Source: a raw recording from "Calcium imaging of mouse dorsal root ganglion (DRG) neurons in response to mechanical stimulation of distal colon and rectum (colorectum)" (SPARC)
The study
The authors image dorsal root ganglia (DRG) kept connected to the colorectum ex vivo, apply mechanical stimuli (distension, mucosal shear) and then chemical ones to the bowel, and map which neurons respond.

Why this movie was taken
It is one of many recordings, collected ganglion by ganglion to test each stimulus; it was not chosen for what it shows and may be uneventful. It shows the L1 DRG of a male mouse (17.2 weeks, saline group). VGLUT2 sensory neurons express GCaMP6f (brighter when calcium rises); widefield. By its file name the stimulus is mucosal shear, fluid flow along the colorectal lining; onset times are not recorded. Only a small share of a ganglion's neurons serve the colon. Top: fluorescence as deposited, reduced in size. Bottom: same field, aligned, each spot's rise over its baseline relative to its surroundings (black none, white 4%), lightly smoothed; it hides whole-field changes, and focus shifts, movement, debris or dust can light it up. 175 frames, one in 12 of 2100, over about 35 s (timed from this mouse's other recordings); brief events can be missed. Scale unknown.

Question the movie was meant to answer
Do any neurons in this ganglion change their calcium signal during the shear recording, and if so which and when?

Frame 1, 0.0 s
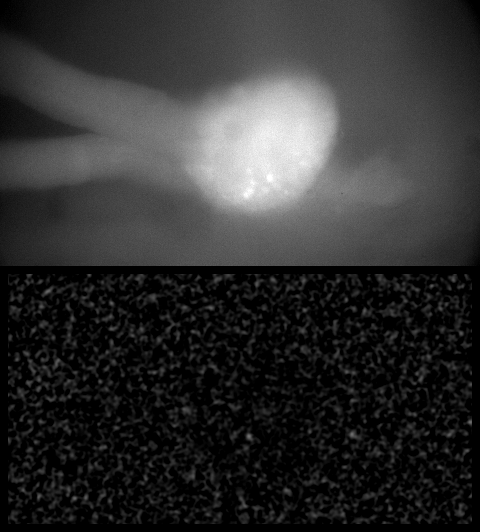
The L1 dorsal root ganglion holds the cell bodies of sensory neurons whose single axon splits, one branch running to the periphery and the other to the spinal cord. Here the ganglion is the bright oval, with two nerve trunks joining it on one side and a fainter one leaving the other. Which are roots and which is peripheral nerve cannot be told from this frame. At this level, colonic afferents are known to travel mainly with the sympathetic (lumbar splanchnic) nerves, and they are a small minority among neurons serving skin, muscle and other viscera.

Fluid shear along the mucosa should deform endings in the colon wall, open mechanosensitive channels and start action potentials. Spikes that invade the soma open voltage-gated calcium channels, and GCaMP6f brightens within a fraction of a second, then fades over roughly a second or less after firing stops.

Most of the ganglion appears quiet. A cluster of somata near one edge stands out, probably from high resting calcium, strong expression or a superficial position; brightness alone does not show firing. Most other cells blend into out-of-focus glow. The rise map is noisy, but one small spot on the inner side of that cluster stands clearly above the flicker and sits on a faint small soma. One frame cannot say whether that cell is active.

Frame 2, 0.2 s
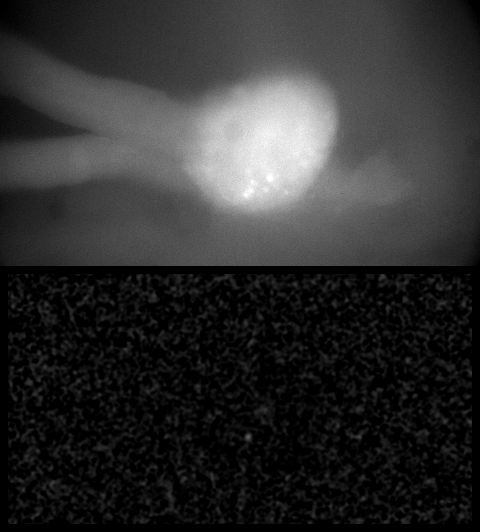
The ganglion shows no new response. No further soma switches on between the two frames, and a volley from the colon strong enough to load cell bodies with calcium would normally brighten GCaMP6f within about this interval.

The small soma on the inner side of the bright cluster is still raised, in the same place and well above the flicker, so the signal there is not random noise. It could be one neuron that entered the recording with raised calcium, from ongoing firing or a spike just before the start. If it is calcium left from a few earlier spikes, it should fade over the next second or so; if the cell is firing, it should last longer.

The other clustered somata stay bright without a matching rise, which fits high resting signal better than new firing. Nothing here shows whether shear has begun.

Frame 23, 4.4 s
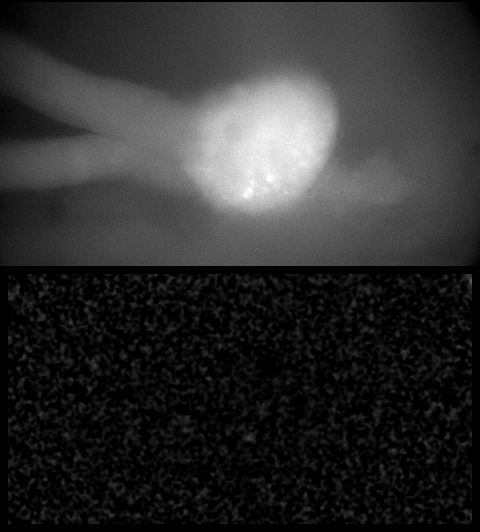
One small neuron beside the bright cluster keeps its calcium raised through these four seconds, while the rest of the ganglion stays quiet. Its signal eases from about 2.4% to about 1.5% above its lowest level, dipping near 2.4 s and recovering by 3.6 s, but it does not return to rest. A single short burst before the recording should have faded within a second or two, so low ongoing firing is the likelier cause, though slow calcium clearance after a larger load is possible.

The tissue shifts very slightly at about 4.4 s, far too little to produce a change of this size at that soma, and neighbouring bright somata do not change with it. That makes movement a poor explanation.

The other clustered somata remain bright without rising, which continues to fit high resting signal. Either shear has not begun, or it is not driving visible cell bodies here; ongoing firing that was present from the first frame gives no clue to onset.

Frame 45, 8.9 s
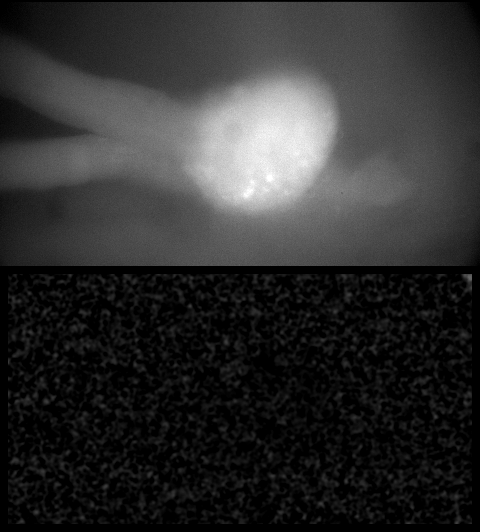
The small neuron beside the bright cluster holds its raised calcium until about 7.6 s and then begins to lose it. Its signal stays near 1.6% through this stretch, falls from about 7.8 s and is close to the flicker by 8.9 s. Firing that continued for several seconds and then slowed or stopped would give this plateau and fall, with GCaMP6f and the cell's own calcium pumps setting the decline.

Focus does not explain it: the clustered somata are equally sharp throughout, and the tissue makes no lasting shift as the signal falls. The change is confined to this one soma.

The other bright somata hold steady, as expected if resting calcium or expression sets their brightness. No other neuron is recruited. If shear is already under way, any L1 afferents it excites are not otherwise visibly loading their cell bodies; it may equally not have started.

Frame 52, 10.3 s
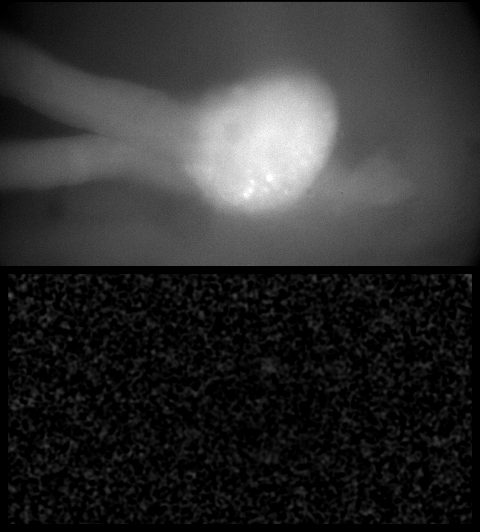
A second, separate site in the ganglion begins to gain calcium, the clearest onset so far. In the half away from the bright cluster a round patch starts to brighten at about 9.5 s and reaches roughly 1% above its previous flat level by 10.3 s, well above the variation elsewhere in the ganglion. No separate soma is resolved there, and the patch is about twice as wide as the small in-focus somata, as expected for a neuron below or above the focal plane whose light is spread by tissue.

The somata do not change in sharpness as it starts and the tissue does not shift, so focus or movement is an unlikely cause. A neuron starting to fire fits best. Whether flow along the mucosa triggered it cannot be judged without an onset time.

The small neuron beside the cluster meanwhile finishes returning to its low level by about 10 s. The other clustered somata stay steady.

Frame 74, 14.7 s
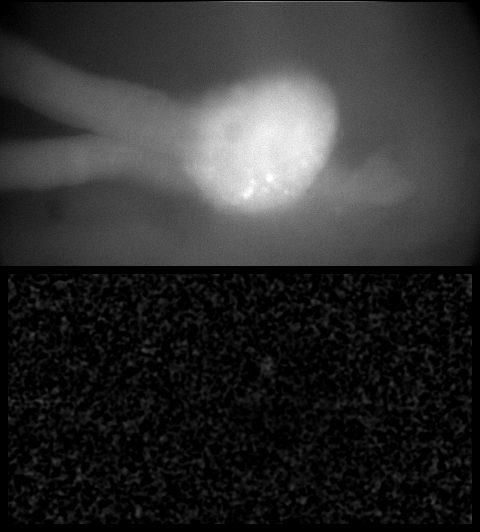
One site in the ganglion now behaves like an active neuron. The patch in the half away from the bright cluster reaches its peak at about 10.5 to 11.2 s, roughly 1.6% above its earlier level, eases to about 1.1% by 12 s and then stays raised in the same place through 14.7 s. The rise takes about 1.5 s and is several times larger than the variation at other places in the ganglion.

GCaMP6f from a single brief burst should largely fade within a second or two, so a signal lasting over four seconds suggests continued firing. A slowly adapting neuron that fires a stronger initial burst and then a lower rate could produce this peak and plateau. Mitochondria could also hold it: in sensory neurons a plateau on the falling calcium signal is known to mark mitochondrial buffering of larger loads (PMC3481352). The diffuse outline fits a cell out of the focal plane, and the true calcium change is probably diluted by glow from its neighbours.

The small neuron beside the cluster stays low, apart from a slight, uncertain lift near 14 s. A one-frame speck at the nearby ganglion edge at 11.7 s is not an event. Whether the patch follows shear is unknown without an onset time.

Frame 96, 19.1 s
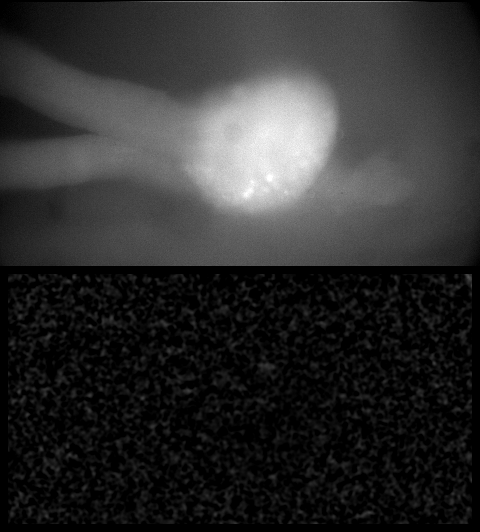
The out-of-focus neuron, as the patch probably is, holds its raised calcium with little loss. Its signal stays near 1.2% above the earlier flat level from 14.7 to about 19 s, in the same place and clearly above the variation elsewhere, with only small ups and downs that cannot be counted as separate bursts.

A plateau this long means calcium entry and removal are nearly balanced. Steady low-rate firing would do that; slow release of calcium from mitochondria after the first burst could too, and the two cannot be separated here. The near-constant level, rather than a continuous decline, leans slightly toward continued firing. A transient focus change is unlikely because the sharp somata keep their sharpness.

The small neuron beside the bright cluster stays near its low level, and no other neuron joins in. One slowly adapting cell is the only sustained change at this stage, and its link to shear is untested.

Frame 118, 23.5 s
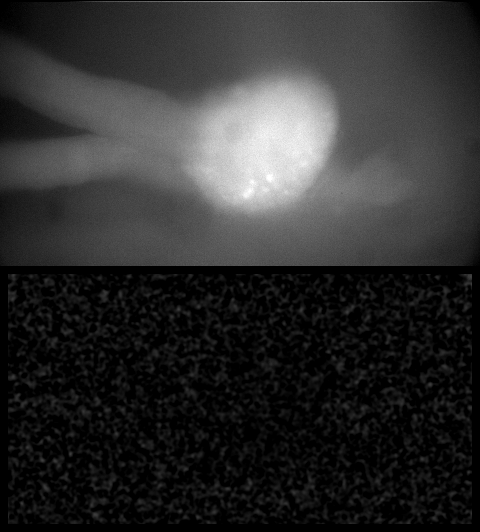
The out-of-focus neuron's calcium steps down slightly but does not return to rest. The patch eases from about 1.2% to 0.9 to 1.0% above its earlier level near 19 to 20 s and then holds there through 23.5 s. Single frames make it look fainter or brighter, but the average level is steady and well above the variation elsewhere in the ganglion.

Its calcium has now been raised for about 14 s. A discharge that has slowed to a lower, steady rate would give this, as would slow mitochondrial release; a brief burst alone would not, given how fast GCaMP6f itself fades.

A second speck near the middle of the ganglion at 20.5 s lies on the rim of a fixed out-of-focus spot, probably dust, so it is not a cell. The clustered somata stay steady, and no other neuron is recruited.

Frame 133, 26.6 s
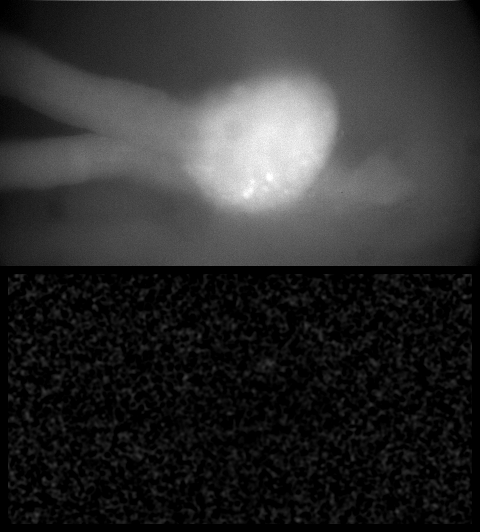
The out-of-focus neuron keeps its calcium raised, still about 1% above its earlier level from 23.5 to 26.6 s. It fades in and out of view in single frames, but the averaged signal does not lapse, so this is one continuing elevation and not a series of returns. Sustained low-rate firing or slow calcium release remains the likely cause.

The small neuron on the inner side of the bright cluster also gives a short rise, from about 24.1 to 24.7 s, a little over 1% above its low level. Its brevity fits a few spikes with the usual GCaMP6f decay, and it supports the idea that this cell fires intermittently. The event is small, so some doubt remains.

The tissue shifts slightly at 26.6 s, too little to account for either signal. The other clustered somata stay steady and the nerve trunks show only flicker. Nothing here suggests wider recruitment by shear, whether or not flow is on.

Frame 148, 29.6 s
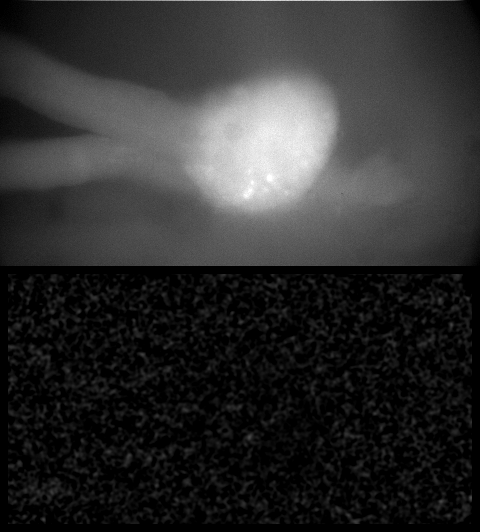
The out-of-focus neuron's calcium is now drifting down: its patch averages about 0.8% above the earlier level from 26.6 to 28 s and about 0.7% from 28 to 29.6 s. It is too faint to see in single frames by the end, but it has not yet returned to rest. Slowing firing or the last of a slow calcium clearance would look like this.

The small neuron on the inner side of the bright cluster is active again, rising briefly at about 27.8 to 28.4 s, falling, and rising once more from about 29.4 s. Short rises that fade within about a second resemble GCaMP6f responses to a few spikes. The cluster does not become sharper as they happen, the brighter neighbours do not change with them, and the small tissue shift settling over this period would move that soma's signal by less than a tenth of a percent. Intermittent firing therefore fits better than focus or movement.

No other neuron joins in. These two cells follow their own time courses, which gives no sign of a common drive from shear.

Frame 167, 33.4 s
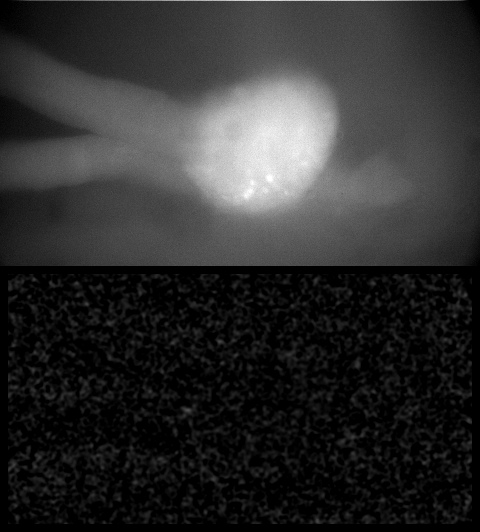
A new, brief calcium-like event appears near the ganglion margin, on the side away from where the trunks enter. A compact spot brightens from about 30.4 s, peaks at 30.8 s some 3 to 4% above its surroundings and fades by about 31.8 s, staying in one place. A fast rise and a decay over about a second are what GCaMP6f gives for a short burst of spikes. No soma is resolved there and the spot is smaller than the resolved somata, so a fibre, a partly hidden small cell or a passing particle are all possible; this is the sharpest transient so far, but seen only once.

The small neuron beside the bright cluster stays raised, about 1.3 to 1.7% above its low level, as if firing more steadily. The out-of-focus neuron continues to sink, to about 0.5%.

A weak spot where the trunks enter, at 32.8 to 33.4 s, lies on the rim of a fixed out-of-focus spot, probably dust, and is not a cell. The whole field dims slightly from about 32.8 s, background included, so that is not neuronal. The other somata hold steady.

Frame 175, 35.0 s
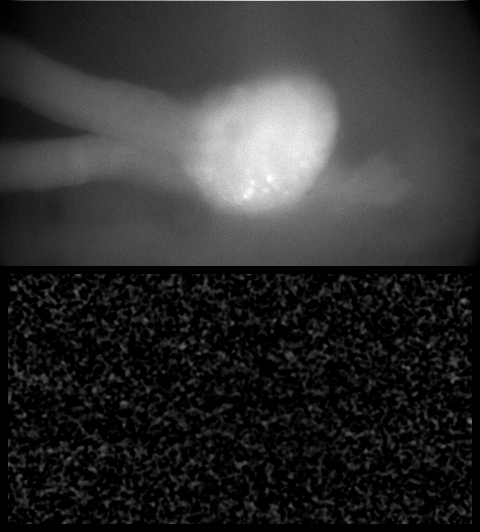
The ganglion ends the recording with its main calcium rise over and one small neuron still slightly active. The out-of-focus neuron is back to about its starting level, within the variation seen elsewhere, so its elevation lasted over 20 s from its start near 9.5 s. The small neuron on the inner side of the bright cluster stays about 1.3% above its low level, though the noise is larger here. The spot at the trunk entrance fades by 34 s. The stronger flicker at 35.0 s covers the tissue-free background too, so it is not neuronal.

Over the whole recording three sites changed their signal, each at its own times: the small neuron early and late, the out-of-focus neuron from about 9.5 s, and a one-second spot at the margin near 31 s. The bright clustered somata stayed steady, and no group of neurons responded together. Without an onset time none of these can be tied to shear. Few responders would be expected at L1: mucosal afferents are reported as only about 4% of mechanosensitive afferents in the mouse splanchnic nerves (PMC6288476). Brief events between sampled frames could also be missed.

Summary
Sensory neurons in the L1 ganglion have endings in the periphery. Shear along the colon lining should open mechanosensitive channels in some of them, and spikes reaching the soma would let calcium in and brighten GCaMP6f. Over 35 s most of the ganglion stayed quiet, but three sites changed. A small neuron on the inner side of a bright cluster began about 2.4% above its low level, stayed raised to about 7.6 s, fell to its low level by 10 s, rose briefly near 24.4 and 28.1 s, and stayed up from about 29.5 s. In the opposite half a round patch, probably one neuron out of the focal plane, rose from about 9.5 s to roughly 1.6% at 10.5 to 11.2 s, held near 1.2% to 19 s and about 1% to 26.6 s, and was back to baseline by about 34 s. A compact spot at the margin flashed by 3 to 4% from 30.4 to 31.8 s. The somata kept their sharpness, and the small tissue shifts were too slight to explain the first two. The other clustered somata stayed bright and steady, which fits high resting calcium, expression or a superficial position better than firing. No group of neurons was recruited together.

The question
Some cells do change their calcium signal, but the movie cannot say that shear caused it. The small neuron was already active at 0.0 s, and in a distension recording of the same ganglion and focal plane it also fluctuates by 1 to 2%, so it is probably firing on its own. The out-of-focus neuron is the best candidate responder: flat for 9 s, then a clear onset and a plateau (visible at 11.1 and 16.1 s, gone at 35.0 s). Its rise is real but small and slow, well below the 3% within 200 ms used to count a transient in an earlier study with this kind of preparation (PMC6513768), perhaps because its light is diluted by surrounding glow. The margin spot near 31 s is brief, happened once and has no resolved soma. Without a shear onset time none can be tied to flow. Few responders are expected here: mucosal afferents are reported as about 4% of mechanosensitive splanchnic afferents, and muscular/mucosal ones are absent from that pathway in mice (PMC6288476). Deep or brief responses remain possible.

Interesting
1. The out-of-focus neuron's calcium stayed up for over 20 s, far longer than GCaMP6f decay after a burst. That suggests sustained firing or slow mitochondrial release. Splanchnic and pelvic mucosal afferents usually answer a stroke with a brief burst (PMC6288476), so this would need prolonged flow, another afferent class, or a cell unrelated to the colon. I am confident of the rise, less of its cause. Timed, repeated shear with optical sectioning, nerve block and a mitochondrial calcium-exchange blocker would test this.

2. The small neuron beside the cluster fires on and off, probably spontaneously. Colorectal mucosal afferents are described as generally silent at rest (PMC6288476), so it is more likely another cell type or an injured or irritated neuron. I am fairly confident of the fluctuation. Recording before any stimulus, then tracing from the colon, would tell.

3. The bright clustered somata hold a steady signal. They may have high expression, raised resting calcium, or damage, since unhealthy cells can fill with GCaMP and stop responding. I am confident of the steadiness, not the cause. High-potassium stimulation, resting-calcium measurement and confocal imaging for nuclear filling would separate these. The darker round area toward the trunk side is not a biological feature: it stays at almost the same place in other recordings of this ganglion, even at another focal plane, so it is probably dust.

